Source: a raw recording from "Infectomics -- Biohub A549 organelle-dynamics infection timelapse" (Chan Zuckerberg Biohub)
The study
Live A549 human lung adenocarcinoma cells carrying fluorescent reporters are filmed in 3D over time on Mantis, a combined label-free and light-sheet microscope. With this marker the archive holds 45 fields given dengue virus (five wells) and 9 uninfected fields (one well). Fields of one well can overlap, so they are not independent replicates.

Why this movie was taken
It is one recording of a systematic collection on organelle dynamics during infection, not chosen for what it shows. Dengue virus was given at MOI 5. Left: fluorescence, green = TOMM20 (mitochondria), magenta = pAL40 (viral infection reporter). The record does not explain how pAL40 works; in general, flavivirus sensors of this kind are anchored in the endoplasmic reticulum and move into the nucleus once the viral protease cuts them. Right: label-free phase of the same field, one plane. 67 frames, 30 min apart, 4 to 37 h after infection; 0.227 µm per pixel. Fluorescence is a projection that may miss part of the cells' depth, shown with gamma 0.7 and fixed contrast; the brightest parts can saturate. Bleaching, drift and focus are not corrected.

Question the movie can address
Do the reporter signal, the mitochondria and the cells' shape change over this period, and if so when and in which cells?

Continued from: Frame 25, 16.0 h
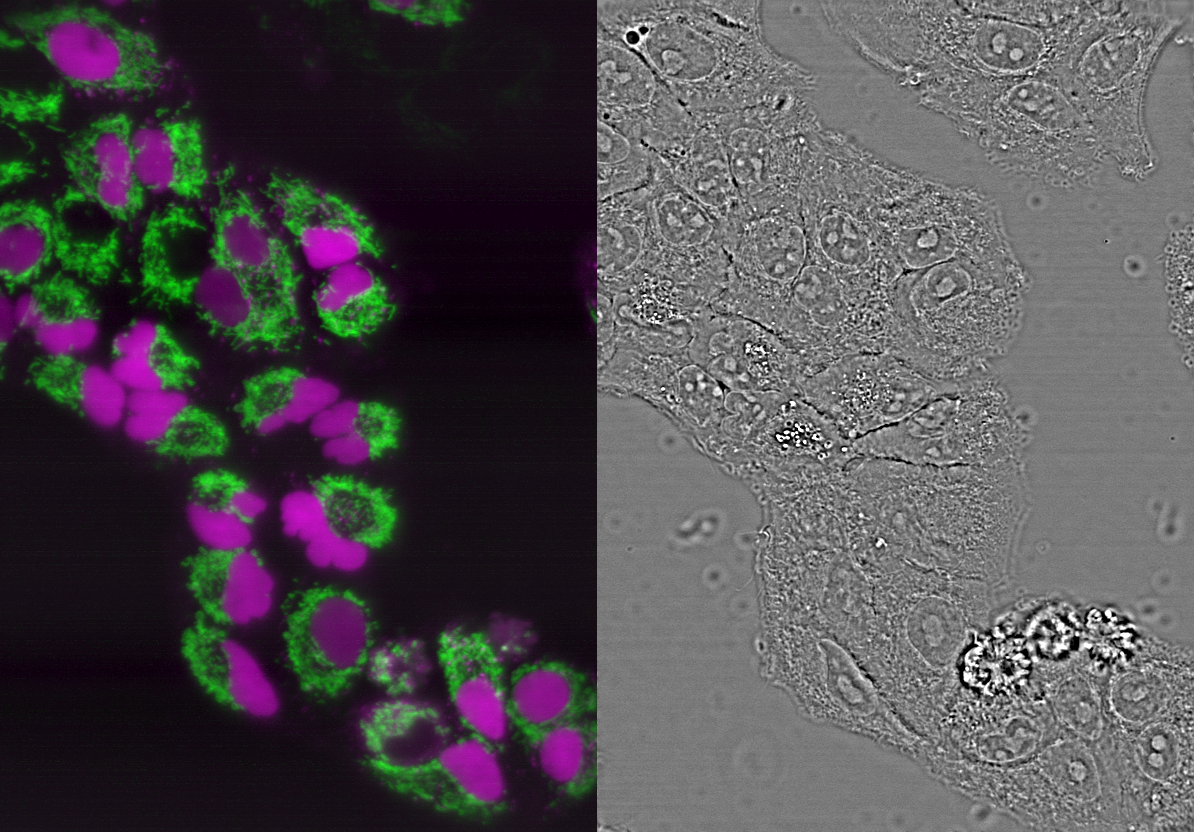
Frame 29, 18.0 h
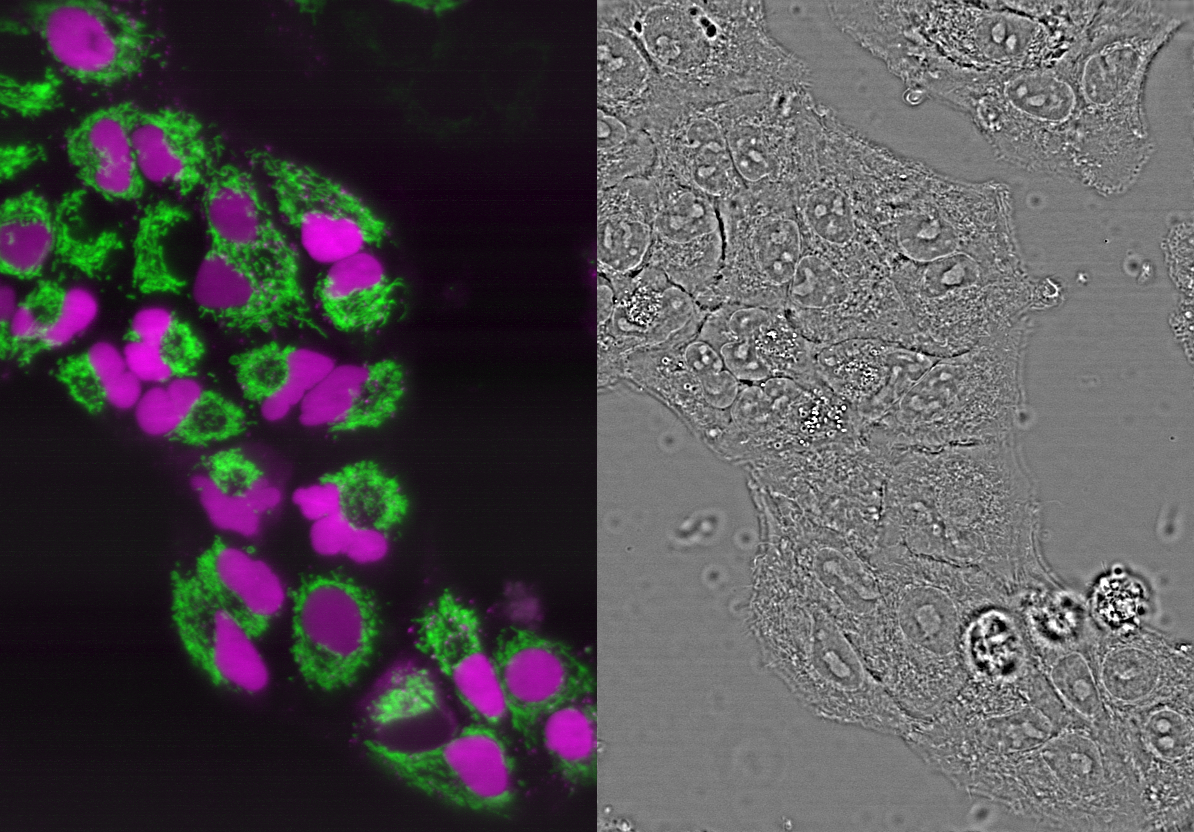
Two reporter-positive cells in the middle of the strand probably suffer nuclear envelope rupture in interphase, unlike the earlier mitotic releases. In the right-hand one, the deeply lobed nucleus dims at 17.5 h as pAL40 haze fills the cytoplasm, and by 18 h the reporter is concentrated again, suggesting resealing and reimport. Its neighbour shows the same leak at 18 h, outcome unknown. Both stay flat, do not divide, and keep their mitochondria clustered, so mitosis is unlikely; a brief change in pore permeability is possible. The lobes persist for hours around compact mitochondrial masses, weakening the recent-mitosis explanation and favouring mechanical crowding, perhaps by viral replication membranes.

In the lower cluster, one flat cell gains cytoplasmic pAL40 while its nucleus stays dark and its mitochondria compact into a blurred cap. Blocked import or impending death could explain this. The three apoptotic bodies condense further and largely lose TOMM20. The pAL40-poor sisters remain dark, and most other mitochondria stay threadlike.

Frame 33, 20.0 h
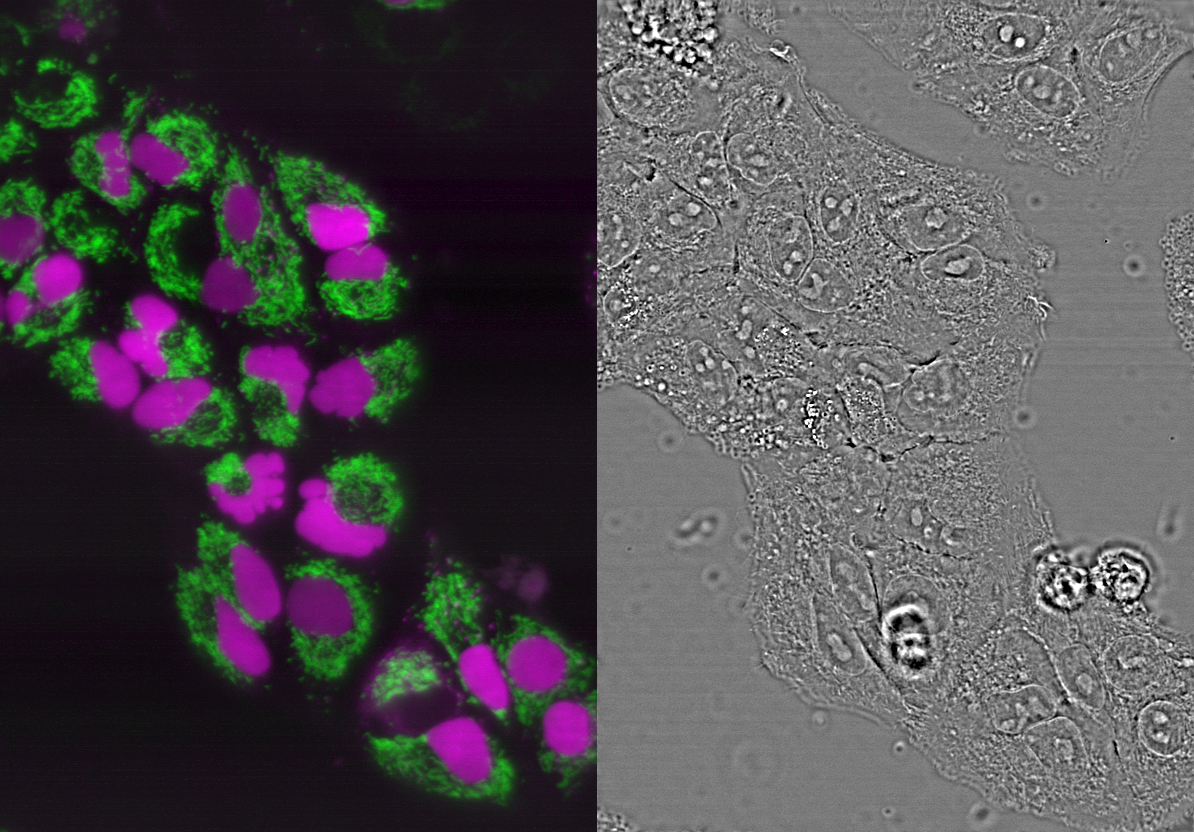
The left middle-strand cell completes the leak-and-recovery cycle seen earlier in its neighbour, strengthening the case for transient interphase nuclear envelope rupture. Its pAL40 floods the flat cytoplasm at 18.5 h, when the nucleus loses roughly half its brightness, and is nuclear again by 19 h without division. A much fainter haze returns at 19.5 h, as if the seal were still weak, and by 20 h the reporter fills a nucleus carved into finger-like lobes, probably resealed and refilled by import. Recovery within about 30 minutes implies that the envelope remains repairable, although a passing change in pore permeability is not excluded. Lobing also becomes clearer in the pair just above, whose nuclei bend around compact mitochondrial masses, consistent with crowding by viral membranes.

At the top of the strand, a reporter-positive cell collapses between 19.5 and 20 h into a granular, refractile mass, with most of its pAL40 and TOMM20 signal lost. This is probably death, now outside the lower cluster. The lower-cluster cell with cytoplasmic pAL40 and a dark nucleus survives, so that state is not immediately lethal. The pAL40-poor sisters stay dark, and most mitochondria remain threadlike.

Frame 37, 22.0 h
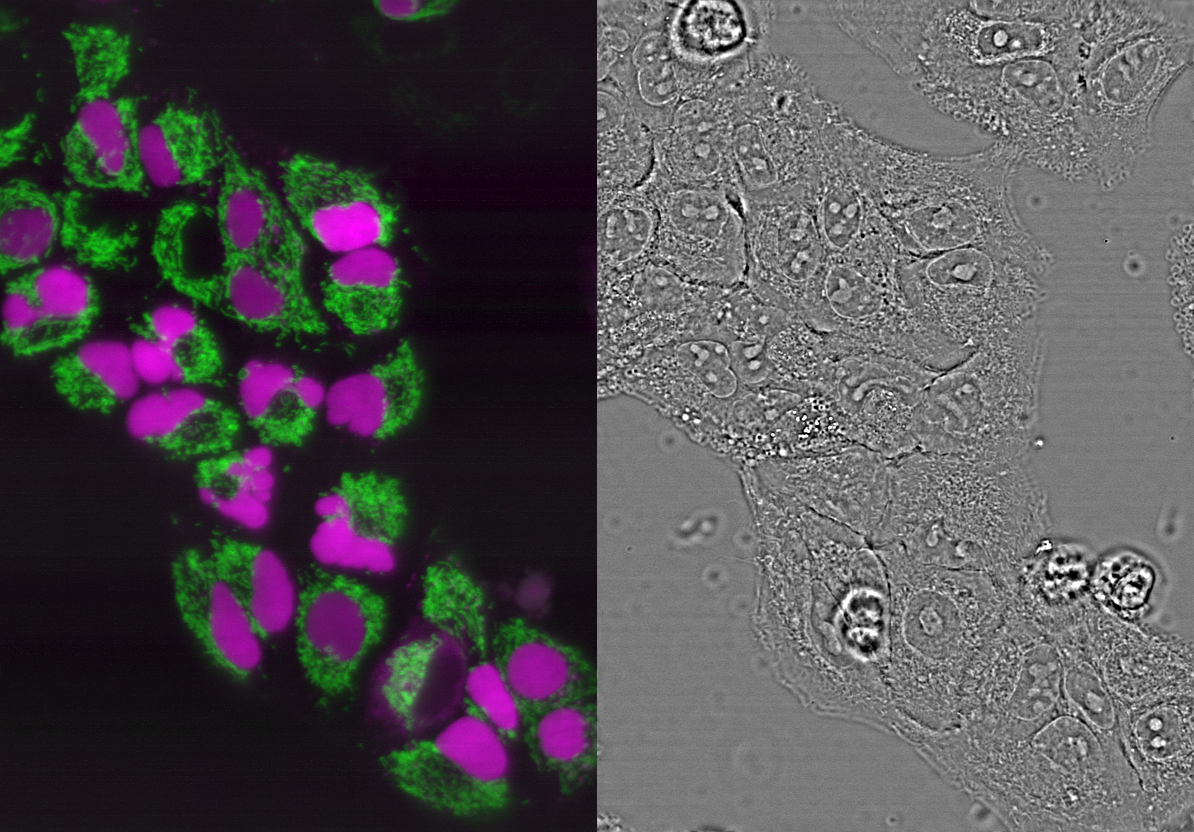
The infected-looking cells are now remodelling their nuclei without leaking or dividing. In the middle strand, one nucleus goes from bent at 20 h to three-lobed by 20.5 h and keeps that form. Its upper-left neighbour's lobes become joined only by a narrow neck, and the finger-like nucleus rearranges its lobes. pAL40 stays inside all of them, so the envelopes are holding for now, including in the two cells that leaked earlier.

The lobes close around rounded zones where mitochondria form a basket with a dim centre. This suggests that something excludes mitochondria there, perhaps viral replication membranes, though the centrosome and Golgi with cytoskeletal pull could do the same; neither is labelled. Mitochondria around these zones remain largely threadlike.

The collapsed cell at the top contracts into a compact refractile body by 22 h, reinforcing the death reading. The lower-cluster cell survives with cytoplasmic pAL40, a dark nucleus and capped mitochondria. The pAL40-poor sisters stay dark. No cell visibly rounds for mitosis, but two hours is too short to show arrest.

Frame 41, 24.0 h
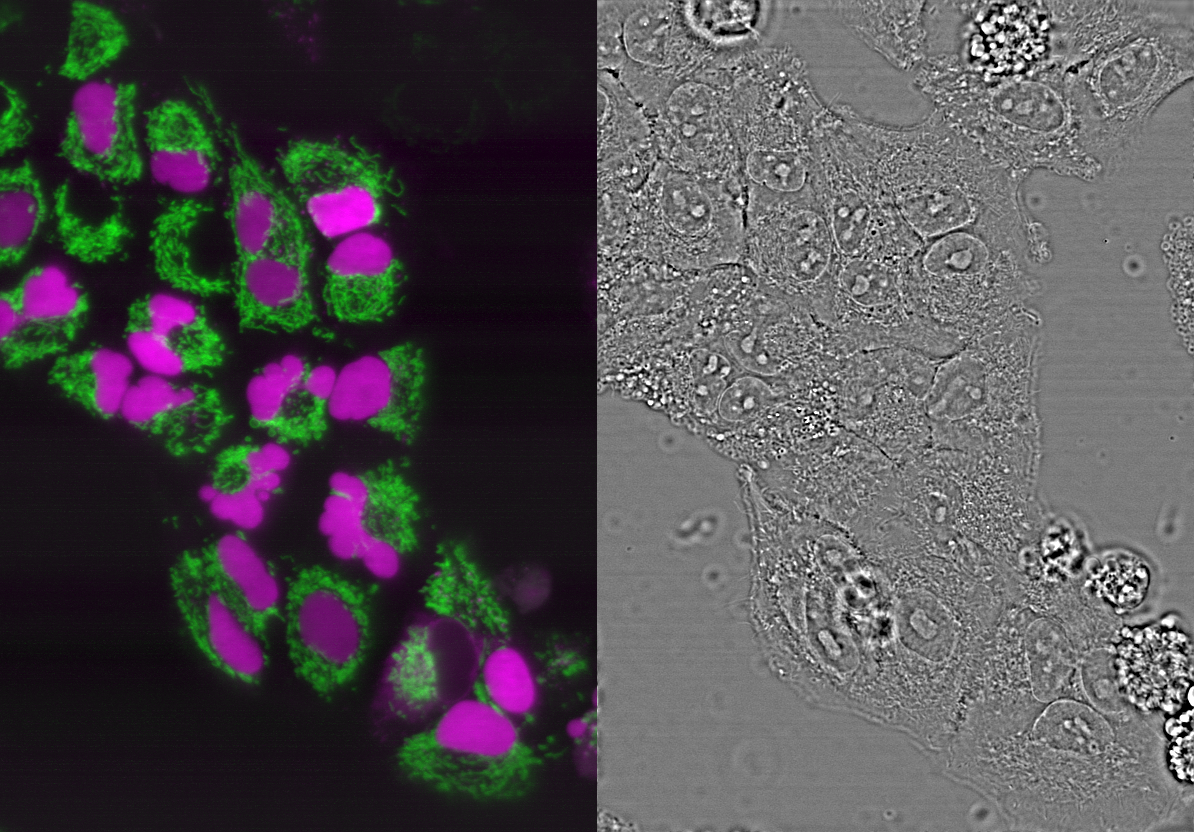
Cell death resumes in the lower cluster, this time taking two reporter-positive neighbours in sequence. The lower one becomes a granular, blebbed mass by 23 h. Its partner then contracts at 23.5 h, its nucleus shrunken but still holding pAL40, and by 24 h that nuclear signal is gone and TOMM20 is sparse. Nuclear shrinkage and blebbing favour apoptosis, but infection, toxic neighbour signals or other stress remain possible causes. Both had smooth nuclei, while the most lobed cells survive, so lobing does not mark the next cell to die. A cell in the separate island also collapses by 23 h.

The finger-like nucleus leaks again: pAL40 hazes its flat cytoplasm at 22.5 h and is nuclear by 23 h. This recurrence without division suggests a chronically weak envelope that still reseals, or repeated pore changes. Lobing also deepens in neighbours around mitochondrial baskets.

The lower-cluster cell with a dark nucleus persists, and the pAL40-poor sisters stay dark.

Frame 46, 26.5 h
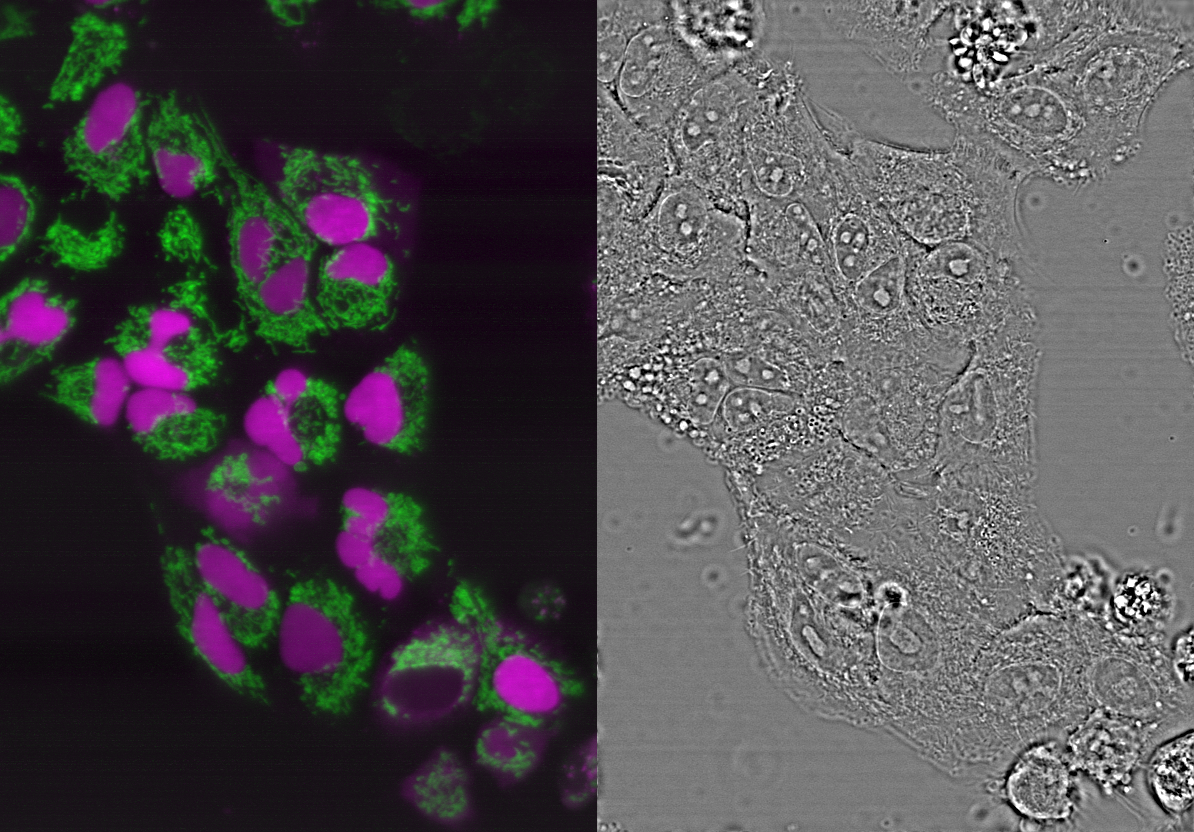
Division and nuclear leakage are both going on in this culture at 26 h. The lower-cluster cell with a bright, smooth nucleus loses its nuclear pAL40 and disperses its mitochondria at 26 h; by 26.5 h two rounded TOMM20-positive bodies stand in its place, probably daughters, though one looks blebbed and their survival is open. One pAL40-poor cell also divides, two-lobed at 25 h and two mitochondrial patches by 25.5 h. The daughters and the undivided sister stay dark, so these cells still cycle without detectable protease activity. The quiet spell at 22 h was therefore not a general arrest.

The finger-lobed middle-strand nucleus holds its reporter until 26 h, then floods the flat cytoplasm at 26.5 h, its third clear leak, strengthening the case for a weak envelope. In the right-hand pair, the upper cell gains cytoplasmic haze as its nucleus dims and rounds out, probably a partial rupture, although early mitotic entry is possible.

The cell with the dark nucleus survives while its mitochondrial cap spreads along the nuclear edge.

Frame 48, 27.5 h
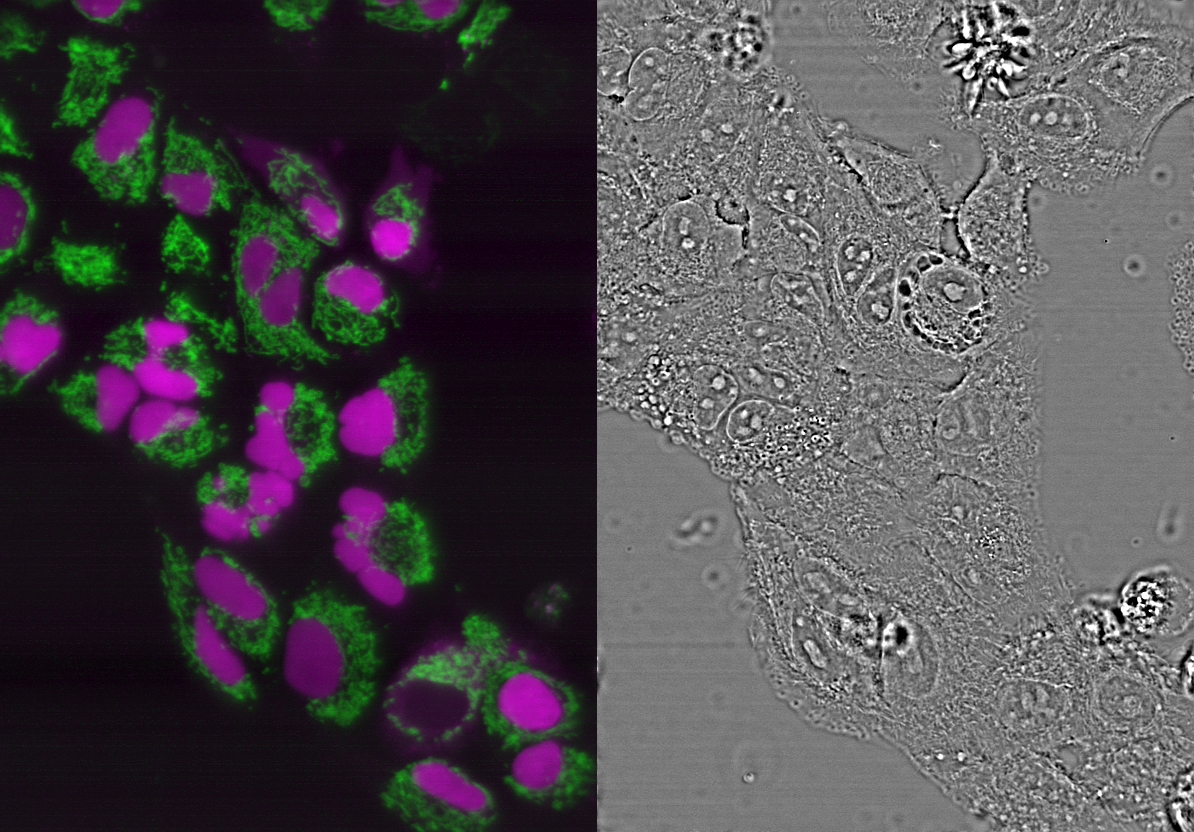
The reporter-positive cells are still completing division. In the right-hand pair, the upper cell disperses its pAL40 throughout the cytoplasm at 27 h and by 27.5 h is two daughters, each with a small pAL40-bright nucleus. Its haze at 26.5 h was therefore early mitotic entry, not the partial rupture I favoured. It retracted but hardly rounded. The lower-cluster daughters also fill their nuclei with pAL40 by 27 h and flatten, so the blebbing there was probably a passing feature of division, not death.

The finger-lobed cell instead has its reporter back in a single lobed nucleus by 27 h, without dividing. Recovery after every clear leak supports repeated rupture and repair, though pore changes remain possible.

The upper cell's undivided partner becomes ringed by dark gaps or vacuoles in phase while its nucleus and mitochondrial threads stay intact. It may be loosening contacts as its neighbour divides, or beginning to retract. The pAL40-poor cells stay dark.

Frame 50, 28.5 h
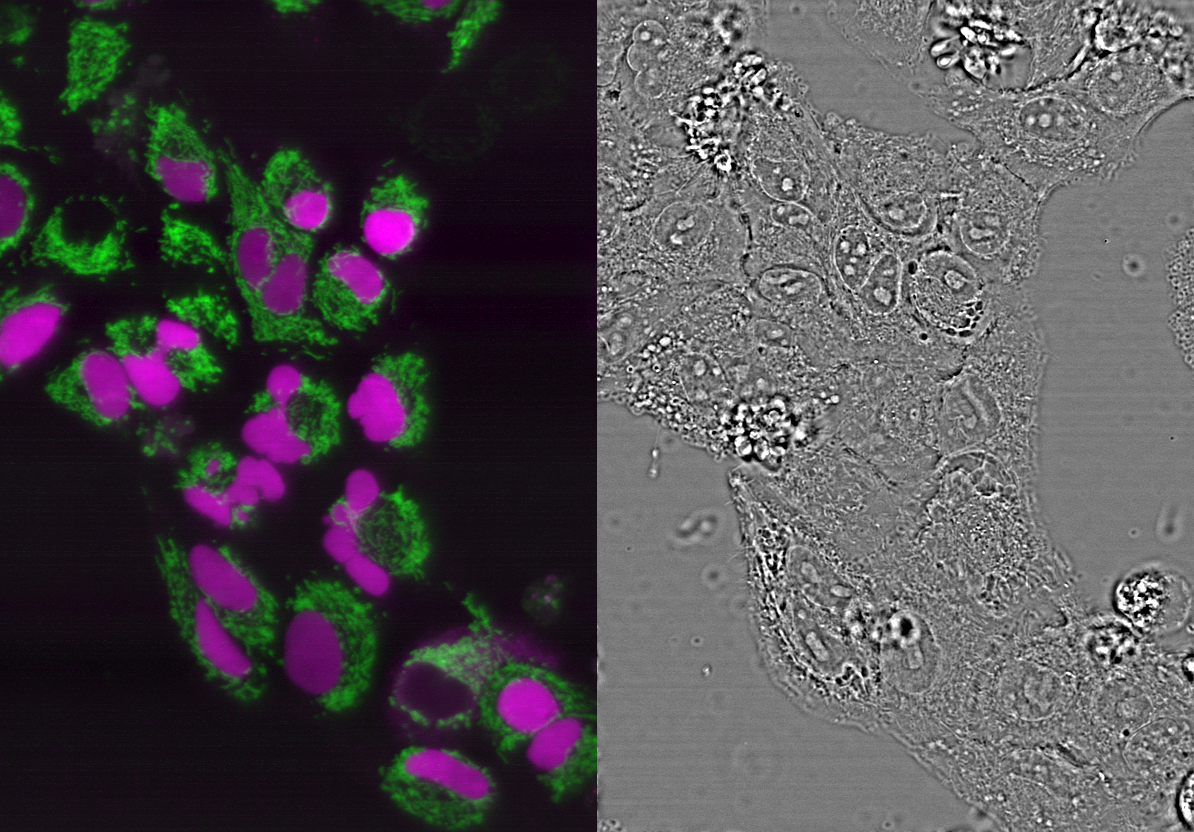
Cell death resumes among reporter-positive cells, now in the upper and middle strand. In the tightly packed middle-strand group, the lower cell is blebbed and refractile by 28 h yet still holds nuclear pAL40. By 28.5 h that compact nuclear signal has fallen to a faint, diffuse trace and TOMM20 is reduced to sparse clumps. Cytoplasmic collapse therefore precedes loss of the nuclear reporter, as in the 24 h death. An upper-strand cell, flat with threadlike mitochondria at 28 h, collapses completely by 28.5 h. This fits rapid apoptosis, though secondary lysis could explain the pAL40 loss. Both had relatively smooth nuclei and strongly lobed neighbours survive, so lobing still does not predict death.

The new right-hand daughters clear their cytoplasmic pAL40 by 28 h, consistent with reimport, and spread. Their undivided neighbour's dark gaps shrink, favouring temporary contact loosening over early death. Similar gaps now edge the smooth-nucleated lower-left pair, whose mitochondria remain threadlike. The pAL40-poor cells stay dark; one spreads its mitochondria around a clear nuclear space.

